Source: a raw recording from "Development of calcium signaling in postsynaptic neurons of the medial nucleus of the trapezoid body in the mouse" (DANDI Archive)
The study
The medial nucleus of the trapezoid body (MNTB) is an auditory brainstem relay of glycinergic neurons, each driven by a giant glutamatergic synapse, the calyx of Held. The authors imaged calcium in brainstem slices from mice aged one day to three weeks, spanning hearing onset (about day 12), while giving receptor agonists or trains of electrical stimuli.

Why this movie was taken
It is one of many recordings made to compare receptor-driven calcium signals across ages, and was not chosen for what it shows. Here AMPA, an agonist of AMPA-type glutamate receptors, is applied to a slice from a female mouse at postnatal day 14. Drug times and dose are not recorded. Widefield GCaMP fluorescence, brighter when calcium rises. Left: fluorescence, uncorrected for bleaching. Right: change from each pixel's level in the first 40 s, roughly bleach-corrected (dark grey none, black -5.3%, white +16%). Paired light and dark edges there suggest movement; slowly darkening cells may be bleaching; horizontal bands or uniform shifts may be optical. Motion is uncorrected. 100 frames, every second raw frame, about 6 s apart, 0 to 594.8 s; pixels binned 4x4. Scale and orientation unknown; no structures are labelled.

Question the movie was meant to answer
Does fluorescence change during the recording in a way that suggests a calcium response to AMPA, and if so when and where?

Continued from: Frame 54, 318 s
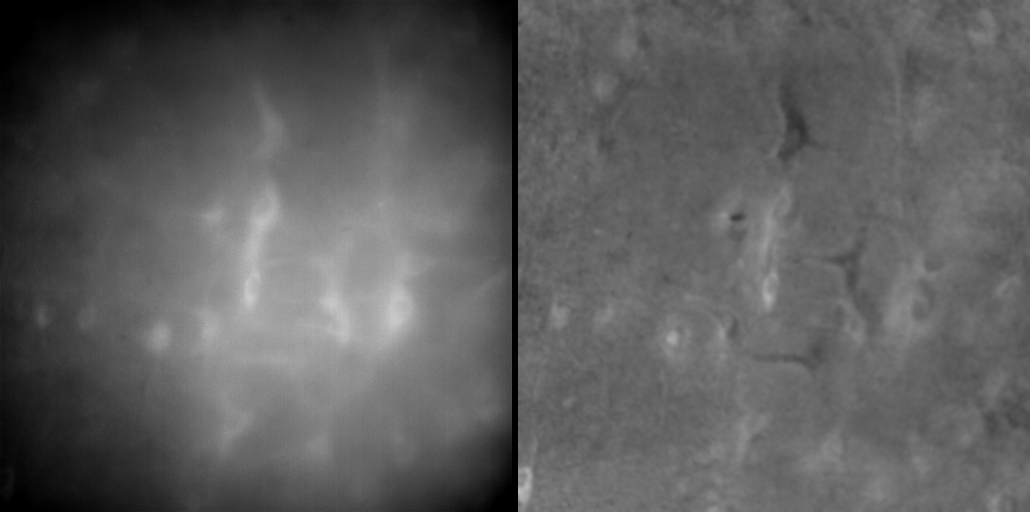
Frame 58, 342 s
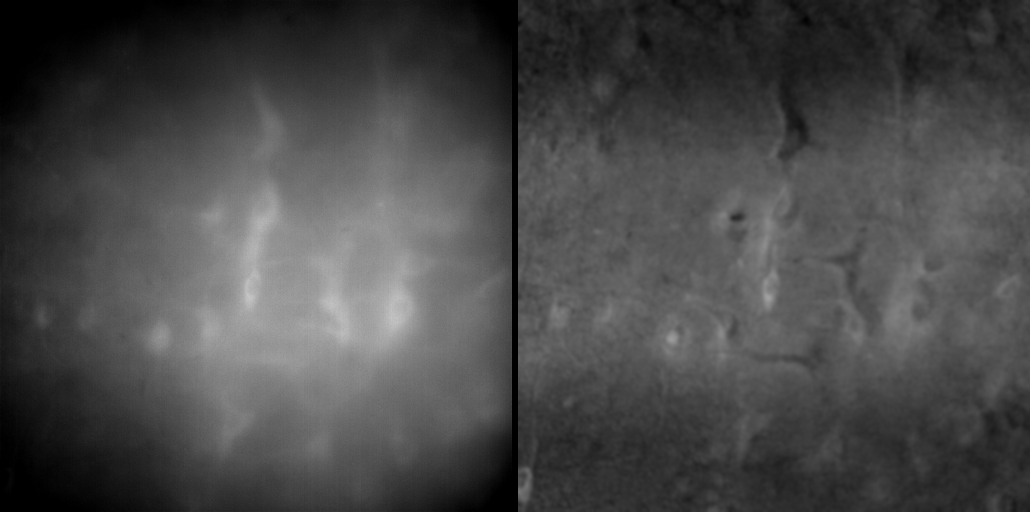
The cells drift a little further toward rest over these 24 s, and none reactivates. The lower crescent's soma loses most of the small excess it still had over its surroundings, while the ring-like end below it, the rounded profile's core and the large neighbour's faint rim fade only slightly. The haze falls with them, from about 3.3% to 2.4%, so clearance still slightly outpaces entry in the out-of-focus tissue as well. GCaMP usually releases calcium within seconds, so slow unbinding can't explain such a tail. A small entry or mitochondrial release nearly matched by extrusion would fit, while a fixed offset from displacement or focus may account for part of the steadier residues, especially in the ring-like end.

The branching and horizontal strands hold their dark contrast, so bleaching and drift add little over this interval.

The loss above and below at 342 s is the recurring optical band. The angular patch near the lower edge dims with the haze around it yet remains faintly paler, so this isn't its calcium recovering.

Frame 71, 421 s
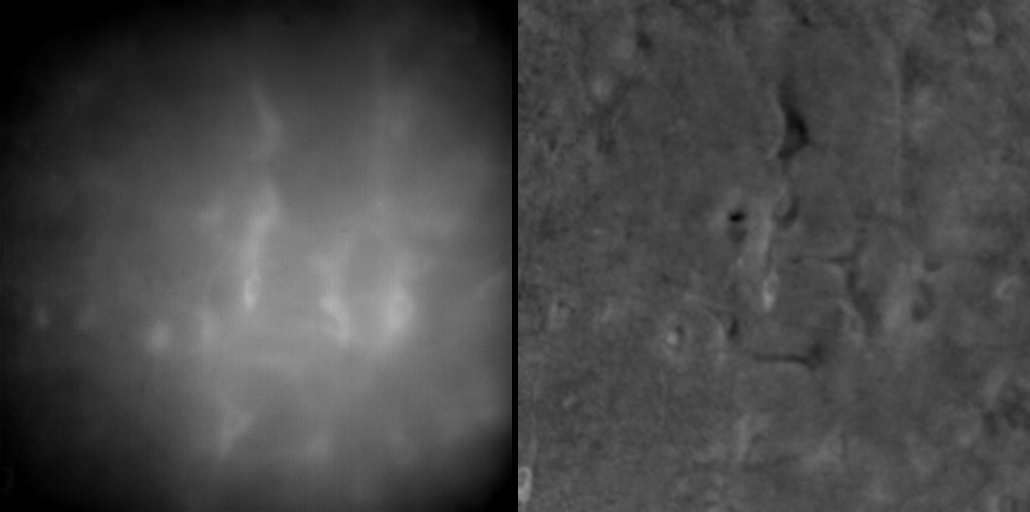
The responding cells drift further toward resting calcium, with no renewed drive. The strip of process above the ring-like end and the large neighbour's faint elevation lose about three quarters or more of their excess over their surroundings, the rounded profile's core and halo more than half, and the ring-like end only about a fifth. The haze sinks with them, from about 2.4% to below 1%. Over almost 80 s this is too slow to be set by GCaMP unbinding, so it fits extrusion slowly outpacing a small entry or mitochondrial release.

The rounded profile's residue is still falling, so part of it was probably calcium. However, a dark spot now sits beside its core, so displacement contributes, and bleaching could mimic some of the decline. The ring stays crisp while its surroundings blur, so focus may hold up its signal.

The upper crescent, the horizontal strand and the small bright profile's dark spot deepen slightly, as continued bleaching with drift would produce. The cells near the lower edge stay faintly raised once the optical band lifts by 354 s.

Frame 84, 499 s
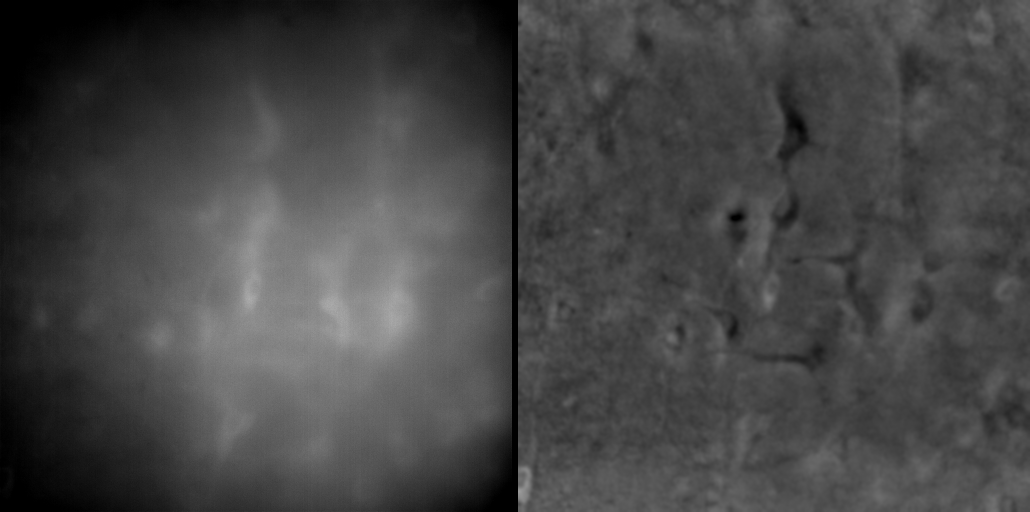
The responding cells keep sinking slowly toward rest over these 78 s, and none reactivates, so the drive behind the response has probably gone or is too weak to refill them. The ring-like end below the lower crescent loses its bright outline gradually, leaving a paler core, and the rounded profile's residue shrinks beside its growing dark spot.

Parts of two strong responders now sit below their starting level: the outer edge of the lower crescent's soma and the centre of the large neighbour. A true calcium undershoot is unlikely, since resting GCaMP has little room to fall. Bleaching of their in-focus sensor, with some drift, fits better, because the non-responding upper crescent and the strands deepen too. These cells' baseline is therefore no longer reliable, and bleaching could hide a small calcium residue or exaggerate the recovery.

The cells near the lower edge stay faintly raised, but the lift there at 457 and 499 s comes as an optical band.

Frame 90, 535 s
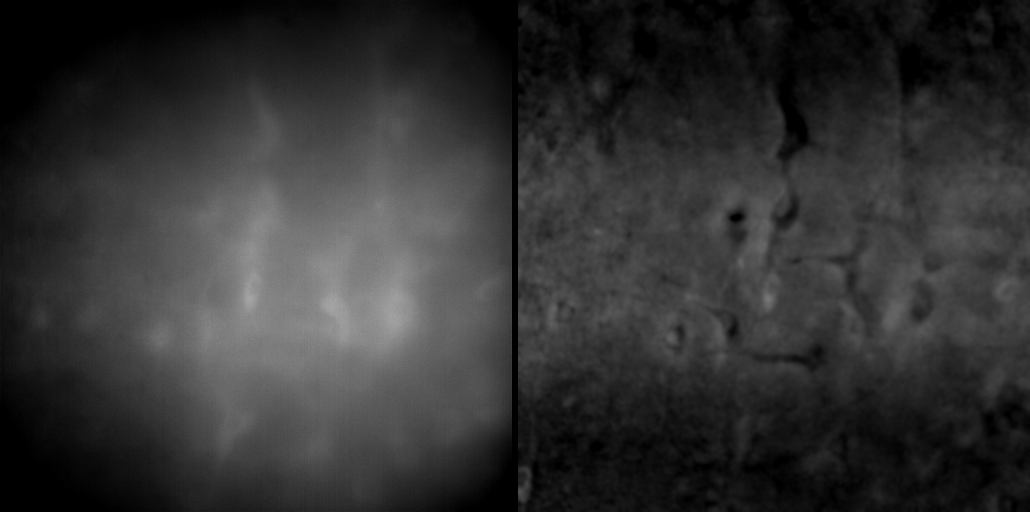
The responding cells hold a nearly steady level over these 36 s, and none reactivates. The ring-like end below the lower crescent, the pale strip of process above it and the rounded profile's core keep almost the same contrast against their surroundings through 529 s, so the slow decline noted earlier is now too small to see. Clearance is probably matching entry or leak, but whether that balance is at the original resting calcium is unclear, because the rough bleach correction itself draws the map toward zero late in the recording. What remains elevated may be a little retained calcium, but the rounded profile's adjoining dark spot and the fixed shapes make displacement and uneven bleaching at least as likely. Without a new stimulus, the movie can't show whether these neurons could respond again.

The deep loss above and below at 535 s is the optical band again: it darkens cells and haze together, while the angular patch near the lower edge stays faintly paler than its surroundings. The upper crescent's extra darkness there is therefore not a calcium fall.

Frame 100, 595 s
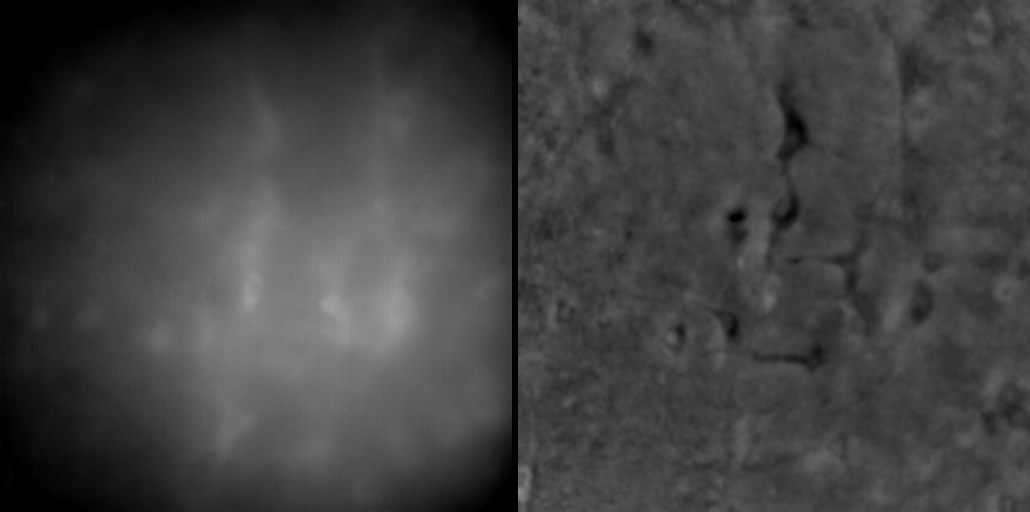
The responding cells end the recording at a steady level, with no renewed calcium entry. The ring-like end below the lower crescent fades very slightly, while the strip of process above it, the rounded profile's core and the angular patch near the lower edge stay faintly paler than parts of their surroundings. Clearance has probably caught up with entry, since the uncorrected haze now fades about as slowly as before the response. A return to the original calcium level isn't shown, because the bleach correction brings the map close to zero here by design, and the tissue has drifted and blurred, so the residue is not a clean calcium reading. The losses above and below at 565 and 589 s each reverse within one frame and are optical.

Over the whole movie, a calcium response is likely: several separate cells and the haze rose together at 144 s, more cells joined at 150 s, the sharp cells peaked at about 150-160 s and the haze near 168 s, before both fell over minutes. That fits calcium entry and depolarisation driven by AMPA, followed by slow washout, desensitisation and extrusion. Without a drug time or a receptor blocker, AMPA as the cause remains an inference, as does the responders' identity as MNTB neurons.

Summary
MNTB principal neurons normally receive fast glutamate input from the calyx of Held. AMPA bypasses the calyx and acts on receptors directly. Because MNTB AMPA receptors are reported to stay calcium-permeable through development (PMC6961283), calcium could enter both through the receptors and through voltage-gated channels opened by depolarisation, opposed by buffering and extrusion.

From 0 to 138 s the labelled cells showed no convincing calcium rise; a faint patch of about 1%, strongest near 102-132 s, was probably a focus change. At 144 s several separate cells rose within one 6 s step, led by the lower crescent and its process, and the haze across the field rose with them. More cells joined at 150 s. The sharp cells stood out most at about 150-160 s, and the haze peaked near 168 s at almost 10%. Both then fell over minutes: the haze had lost about half its peak by 230 s, was near 3% at 318 s and below 1% by 421 s. The upper crescent, most of the branching strand and the horizontal strand gained nothing beyond the haze over them.

In-focus structures darkened, shifted and blurred as the recording went on, so bleaching and drift both distort late values. The map's near-zero ending is built into its bleach correction and does not prove full recovery.

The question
Largely yes, with the cause inferred. Fluorescence changes in a way that suggests a calcium response: it starts between 138 and 144 s, grows through 150-156 s, peaks by 168 s and decays over the next few minutes. It is strongest in the lower crescent and its process, the small bright profile, the large neighbour and the rounded profiles, with weaker rises near the lower edge. A field-wide haze rise is probably out-of-focus tissue. The 144, 150 and 156 s frames show it best: cells brighten along their own outlines without consistent paired edges, and the centre rises, which the optical bands barely affect. In three other AMPA recordings of this dataset (postnatal days 8 and 14) a broad rise also begins at about 150-170 s, which supports a common application time. Without a stored drug time, vehicle control or blocker, AMPA as the cause is still inferred. Small residues after about 342 s are unreliable.

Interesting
1. Responding and non-responding structures lie side by side. The silent ones may be glia or processes with few AMPA receptors or calcium channels, or sensor that reports poorly. I am fairly confident of the selectivity, but not of cell identity. Post-hoc staining for neuronal and glial markers, then a depolarising potassium challenge, would test this.

2. The far end below the lower crescent stayed raised after the soma had faded (276-421 s). It could be a process that clears calcium slowly, or a separate cell; it also stays crisp while its surroundings blur, so a focus shift may hold up its signal. I have low confidence in slow clearance. Confocal stacks with a cell fill, then local imaging while blocking extrusion or mitochondrial uptake, would separate these.

3. Sharp cells levelled off at about 150-160 s, while the haze rose until 168 s, and recovery took minutes, far slower than GCaMP normally releases calcium. The lag could be AMPA diffusing into deeper tissue, and the slow recovery lingering AMPA or slow clearance. I am fairly confident of the timing, but not of its cause. Adding an AMPA-receptor antagonist at the peak would help: a rapid fall would implicate continued receptor drive, whereas an unchanged decay would favour slow clearance.

